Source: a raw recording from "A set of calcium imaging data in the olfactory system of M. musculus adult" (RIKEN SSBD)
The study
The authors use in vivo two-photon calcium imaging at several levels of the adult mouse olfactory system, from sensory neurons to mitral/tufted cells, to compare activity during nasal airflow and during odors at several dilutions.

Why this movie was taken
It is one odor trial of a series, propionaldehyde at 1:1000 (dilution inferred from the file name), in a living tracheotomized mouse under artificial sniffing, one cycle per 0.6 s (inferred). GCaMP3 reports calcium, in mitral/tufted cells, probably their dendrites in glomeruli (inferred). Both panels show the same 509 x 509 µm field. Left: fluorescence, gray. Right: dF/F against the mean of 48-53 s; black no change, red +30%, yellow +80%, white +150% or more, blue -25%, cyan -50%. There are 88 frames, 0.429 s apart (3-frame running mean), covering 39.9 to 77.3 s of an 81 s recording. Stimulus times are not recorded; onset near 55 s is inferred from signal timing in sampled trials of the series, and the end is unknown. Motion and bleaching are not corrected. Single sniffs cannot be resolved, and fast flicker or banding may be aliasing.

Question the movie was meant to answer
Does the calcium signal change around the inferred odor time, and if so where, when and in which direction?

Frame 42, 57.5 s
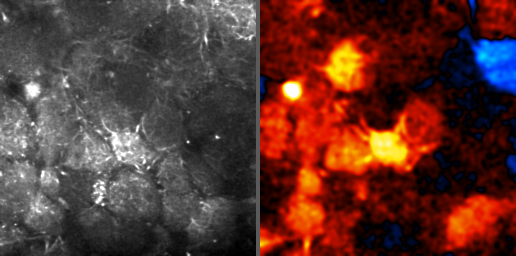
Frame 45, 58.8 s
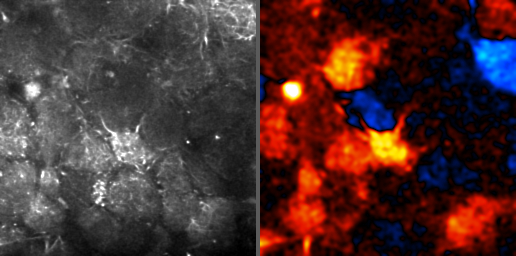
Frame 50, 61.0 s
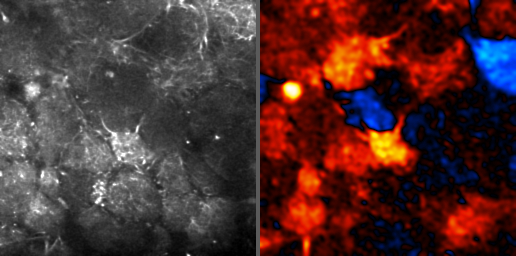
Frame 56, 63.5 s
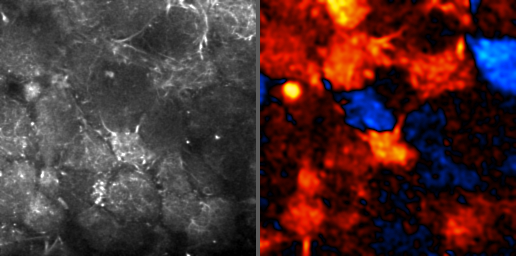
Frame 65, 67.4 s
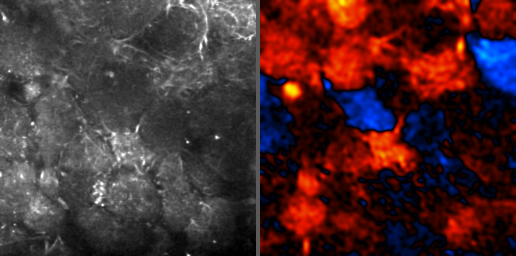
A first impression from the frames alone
One glomerulus flips from strong excitation to lasting suppression within about two seconds while its neighbours stay excited. Seen: signal drops from about +60% at 56.7 s, crosses reference near 58.0 s, reaches -10 to -15% by 58.8 s, and remains near -20% at the end. The central glomerulus touching it stays at 70-100% during the flip. Established: indicator decay alone would stop at baseline. Inference: delayed local inhibition, fast receptor-neuron adaptation with loss of airflow drive, or depolarization block in the sensory neurons. The biphasic course during a maintained odor makes this domain a phasic detector beside tonic ones.

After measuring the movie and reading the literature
One smell-map unit fires briefly, then goes quiet
In one mouse smelling propionaldehyde, one ball-shaped relay unit of the olfactory bulb brightens for about two seconds and then drops below its starting level for at least 19 seconds, in both trials available, while several neighbouring units stay bright until the odor apparently ends.

What cannot be tested comes first: these movies show mitral/tufted calcium only, for one odor, one field and two trials. They cannot say whether sensory input or inhibition causes the change.

What is seen: at the inferred propionaldehyde onset a cluster of glomeruli brightens. One, about 85 um across, peaks near +55% at 56.6 s, crosses its pre-odor level at 57.9 s and stays at -14 to -20% to the end of the file, at least 19 s. The touching central glomerulus is still at 84% at 58.4 s and 51-62% from 60 to 66.5 s. The second trial repeats it, crossing at 57.9 s. Of 18 segmented pieces excited in both trials, this is the only one clearly below reference during the odor in both; three pieces of its right neighbour do so in one trial. Movement, focus, bleaching, display and stray light do not explain it. The running mean blurs its timing but cannot create a lasting negative level.

Two comparisons bear on why. First, ending below the pre-odor level is common after excitation: 13 of 18 excited pieces are below -5% at 70-74 s in both trials, against 0 of 16 unresponsive ones. The flip's fall (time constants 0.67 and 0.94 s) resembles that of the central glomerulus when the odor apparently ends (0.77 s), though the indicator may set both. Second, a top-right glomerulus is suppressed from onset and rebounds above zero at odor end in both trials, while the flipping one does not. So the flip looks like the post-excitation undershoot, entered early.

Evidence against: the upper glomerulus is strongly excited yet shows no undershoot; only 2 of 18 pieces go below -15% in both trials; undershoot hardly depends on peak size; the flip deepens a little at odor end; and the rebound comparison rests on a single glomerulus. I therefore drop the idea of one common floor. Early loss of sensory drive, by adaptation, is my best reading at about 50%; delayed or long-lasting inhibition is at about 33%. 'Phasic detector' describes this trace for one odor, no wider.

The kind is known. PMC8059884, the nearest paper opened, reports adapting, suppressive and biphasic glomerular responses, 3.5% biphasic in glutamate, with MT suppression mostly matching lower glutamate. PMC4585128 ascribes habituation to the periphery. What is left as new is this repeated example and the undershoot-versus-rebound contrast inside one field, which I did not find in the passages I read. The source paper was not available; the file name attributes the trial to a supplementary figure.

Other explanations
Delayed inter- or intraglomerular inhibition, including long-lasting inhibition (about 33%). For: suppression begins 1-2 s after strong activity nearby; MT suppression scales with excitation elsewhere in PMC11908152; undershoot is uneven across glomeruli. Against: no relaxation at odor end, unlike the one top-right suppressed glomerulus; glutamate drive usually falls with suppression in print. Untested here.
Depolarization block or presynaptic depression in sensory neurons (about 12%; overlaps with adaptation). For: steep early stop. Against: in PMC4585128 the nerve-to-MT synapse was not depressed after a 30 s odor. No dilution series here.
Neuropil or out-of-focus light (under 3% as the cause). For: a positive haze of 15-18% surrounds the domain. Against: the interior is uniformly negative with a sharp outline; haze would mask the dip.
Movement, focus, bleaching (under 2%). For: small drift up to 0.35 px. Against: checks and the repeat.
Indicator decay alone (excluded): cannot go below the pre-odor level.

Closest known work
PMC8059884 (opened passages), nearest: glomerular MT and glutamate imaging with adapting, suppressive and biphasic responses; biphasic glutamate in 26/748 glomerulus-odor pairs (3.5%); MT suppression mostly tracks reduced glutamate; OSN adaptation offered as a cause. Differs: 3-4 s odor; no post-odor undershoot comparison in the passages read. Left as new: only this example, with its trial-to-trial repeat and the within-field contrast of undershoot and rebound.
PMC4585128 (opened passages): loss of glomerular response after 30 s odor, ascribed to the periphery; no sign flip in the passages read.
PMC11908152 (opened passages): MT suppression and excitation by concentration, ascribed to intra- and interglomerular inhibition; sign changes across concentration, not time.
PMC3610170 (opened passages): MT glomerular time courses; no biphasic passage found.
PMC4219419 (opened passages): panel includes propanal; no biphasic finding found.
PMC6597857 (abstract opening only): inhalation-linked MTC dynamics.

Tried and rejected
Rejected as causes: movement, focus, bleaching, colour rendering, neuropil spill. A first local-shift run failed on an unsupported argument and was redone. Rejected: that the flip is strictly unique (right neighbour) and my own first claim of a common floor (depths differ, upper glomerulus has none).
Raw-data handling: the 3-frame mean blurs timing by about half a second and may set part of tau, but cannot create a negative plateau. The 48-53 s reference was not unusually high (42-47 s is within about 1% of it). The first 40 s are not in the file, so the reference may itself be a raised, airflow-driven state. The excerpt ends at 77.3 s, so 'lasting' means at least 19 s. Single optical plane. Amplitudes come from a guessed palette (mean lookup error 3.4 colour units, 99th percentile 23); offset not subtracted. Odor end (about 67-68 s) is inferred from the signals.
Segmentation splits some glomeruli and its pieces are not independent.

